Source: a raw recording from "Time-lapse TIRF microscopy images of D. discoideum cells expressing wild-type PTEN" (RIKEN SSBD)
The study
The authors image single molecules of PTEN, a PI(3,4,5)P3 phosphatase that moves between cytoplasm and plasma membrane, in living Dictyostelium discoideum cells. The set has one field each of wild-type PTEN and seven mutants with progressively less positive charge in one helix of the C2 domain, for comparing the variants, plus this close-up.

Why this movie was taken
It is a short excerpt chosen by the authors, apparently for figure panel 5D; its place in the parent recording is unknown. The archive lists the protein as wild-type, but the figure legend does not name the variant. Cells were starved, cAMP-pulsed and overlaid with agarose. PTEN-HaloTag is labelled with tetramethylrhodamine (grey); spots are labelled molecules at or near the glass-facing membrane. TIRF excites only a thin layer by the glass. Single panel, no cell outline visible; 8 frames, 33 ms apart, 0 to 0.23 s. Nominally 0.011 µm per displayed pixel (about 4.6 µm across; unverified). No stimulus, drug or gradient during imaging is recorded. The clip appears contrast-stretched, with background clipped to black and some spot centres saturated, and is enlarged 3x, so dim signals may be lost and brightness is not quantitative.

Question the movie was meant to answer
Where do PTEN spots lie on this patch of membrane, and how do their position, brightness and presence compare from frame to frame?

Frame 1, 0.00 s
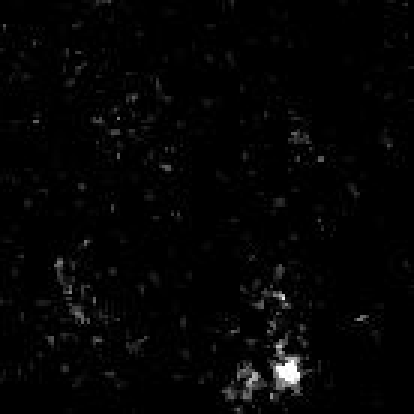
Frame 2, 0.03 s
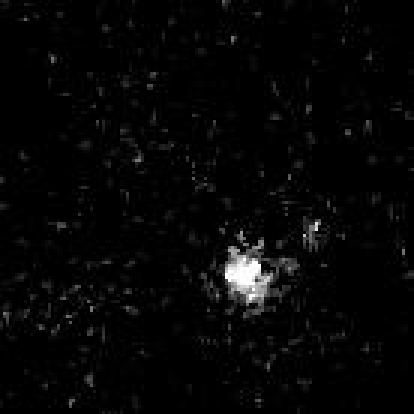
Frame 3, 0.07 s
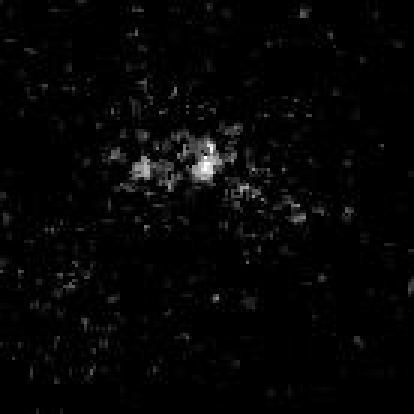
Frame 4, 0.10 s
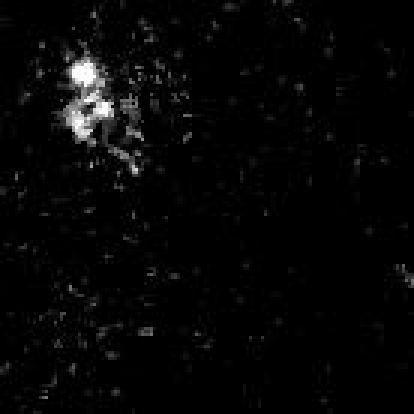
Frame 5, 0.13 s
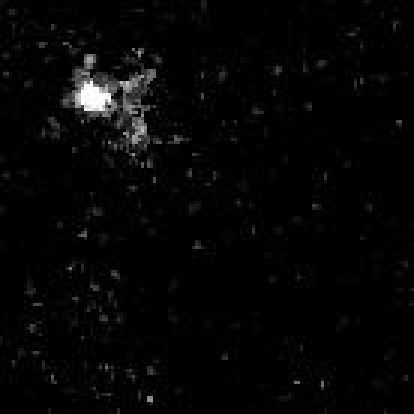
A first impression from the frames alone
PTEN moves sideways at cytosolic speed yet stays in the thin TIRF layer. Seen: a bright PTEN spot is present in every frame from 0.00 to 0.20 s, although its site shifts by about 1.2 to 2.5 µm in four of six steps. If this is one molecule, the earlier jumps imply about 10 to 20 µm²/s. That is plausible for a protein of this size free in cytosol and far above the bound PTEN states in the notes. Inference: a free molecule moving that fast in three dimensions should leave a layer of roughly 0.1 µm in about a millisecond, so being visible in seven frames running needs explaining. PTEN could be touching down again and again by short near-membrane hops, or it could be held by a weak contact with very little drag. The earlier notes compare lateral speeds but do not raise this mismatch with depth. Separate molecules docking in turn would remove the puzzle, and cell thickness here is unknown.

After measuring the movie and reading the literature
PTEN hops along the membrane, already published
In one short hand-picked clip, a bright PTEN signal makes four jumps of 1.2 to 2.5 micrometres between frames yet stays visible near the glass for 0.2 seconds, which fits the repeated membrane "hopping" that the original paper already reports.

What cannot be tested comes first. There is one clip, chosen by the authors, with clipped intensities, no cell outline, no depth information and no proof that successive sites carry the same molecule. Excerpting matters: the clip was very probably picked to show a run of jumps, so it says nothing about frequency.

The observation holds. A dominant signal is present in 7 of 8 frames and makes 4 large steps of 6, of 1.17-2.49 µm, equivalent to 10-47 µm²/s; the other two are 0.26 and 0.03 µm. Old sites return to background at every jump, so frame lag or compression ghosts do not explain it, and a faint background patch stays put. The signal is not always one spot: frames 3-5 are clouds or several blobs and frame 7 is compact.

Is it one molecule? The true frame order is the best of 480 orderings with stationary pairs kept together (P 0.004), but no single bridge between frames is significant, and the 2.49 µm step exceeds the authors' own 2 µm limit for linking hops. One molecule is likely, not shown.

The reader's depth argument is arithmetically sound. At 10-20 µm²/s a free molecule first leaves a 0.1 µm layer in under a millisecond and on return gives only about 3-10% of a bound molecule's signal. Yet the picture of steady sideways motion at cytosolic speed fails. A fast layer without stops gives the observed mix of long and near-zero steps in at most 0.2% of runs, and at 15-30 µm²/s never a frame as compact as frame 7. The run is travel plus stops. Release and rebinding in a deep space gave four long steps in 0-39 of 6,000 runs; thin confinement gave them more often. A layer with stops was not simulated, and a thin lamella or a molecule in the glass cleft is not excluded.

The source paper, PMC4161299, already holds the phenomenon. Its Fig. 5D caption is 'a succession of jumps'. It describes dim double spots and cloud-like spots as an unusually fast mode, measures how long successions last, and proposes that hopping PTEN is unbound but adsorbed nearby by electrostatic interactions. It links repeated hopping mainly to PTEN4, and the archive lists PTEN4, so the clip may not be wild type (inference). Related C2-domain jumps are modelled as bulk-mediated diffusion in PMC4671060.

What is left is a numerical remark on speed against depth, absent from the passages read, which one 33 ms clip cannot settle. Millisecond imaging with depth readout would.

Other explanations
1. Different molecules docking in turn, for all jumps or only at 5->6. For: 2.49 µm exceeds the 2.0 µm linking limit; single bridges not significant. Against: order test P 0.004, one dominant signal at a time, and published excess of rebinding over recruitment. About 0.2. The order test assumes that dockings are independent of earlier sites.

2. Purely free 3D diffusion with returns. Against: later-frame signal only 3-10% of bound, while spots saturate and frame 7 is compact. About 0.02.

3. Fast 2D layer without arrests. Against: joint step pattern in at most 0.2% of runs at any D from 5 to 30, and the frame-7 compactness not reached at D 15-30. About 0.02.

4. Layer with arrests against touch-downs through the cytosol: both are versions of hopping and cannot be separated at 33 ms.

5. Confinement by geometry (lamella below about 0.3 µm, or a labelled molecule in the glass cleft). A 0.3 µm slab without binding gives four long steps in 719 of 6,000 runs at D 15, but like rival 3 it needs arrests. No outline is visible, so not excluded. About 0.06.

6. Drift, frame lag, codec ghosts, blinking. Against; the paper gives blinking a much smaller displacement. About 0.01.

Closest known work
PMC4161299 (opened), the nearest: same protein, cells, dye and very probably the same clip; reports serial hopping and near-membrane adsorption. Left over: only the numerical comparison of lateral speed with depth residence.

PMC4671060 (opened at passages): C2 domains on supported bilayers make micrometre jumps via bulk excursions, sometimes seen at both sites in one frame; cites PTEN hopping. Differs: in vitro, explicit bulk-mediated model (surface D about 2 µm²/s, bulk about 100 times higher).

PMC7048775 and PMC6203803 (opened at search words only): later PTEN single-molecule work; returned passages give bound-state diffusion up to 0.75 µm²/s (PMC6203803) and no hop depth test.

Knight & Falke PH-domain hopping (not opened; known here through the two papers above): in vitro precedent.

PMC7809386 (abstract only): loosely membrane-associated SecA in bacteria; different system.

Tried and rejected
Went against my reading:
- A pure fast layer, which I first leaned to, fails once arrests are counted. Its RMS step at D 15 (1.15-1.16 µm) is also below the observed 1.41.
- Single bridges between frames are not significant, and most vanish at the highest threshold.
- Step 5->6 exceeds the published hop limit.
- A succession this long is rare under the published lifetimes, more so for wild type than PTEN4 (inference from Table 5).

Rejected or weak: brightness conservation (clipped and saturated); one compact spot in every frame; first shuffle test P 0.0004, which leaned on the stationary pairs; random-site null for mean step P 0.007, which leans on the same pairs; first hop simulations with too narrow a parameter range.

Limits: toy models with a flat cell and an assumed 0.1 µm TIRF depth. Rg and signal fractions from clipped images are only roughly comparable with simulated ones.

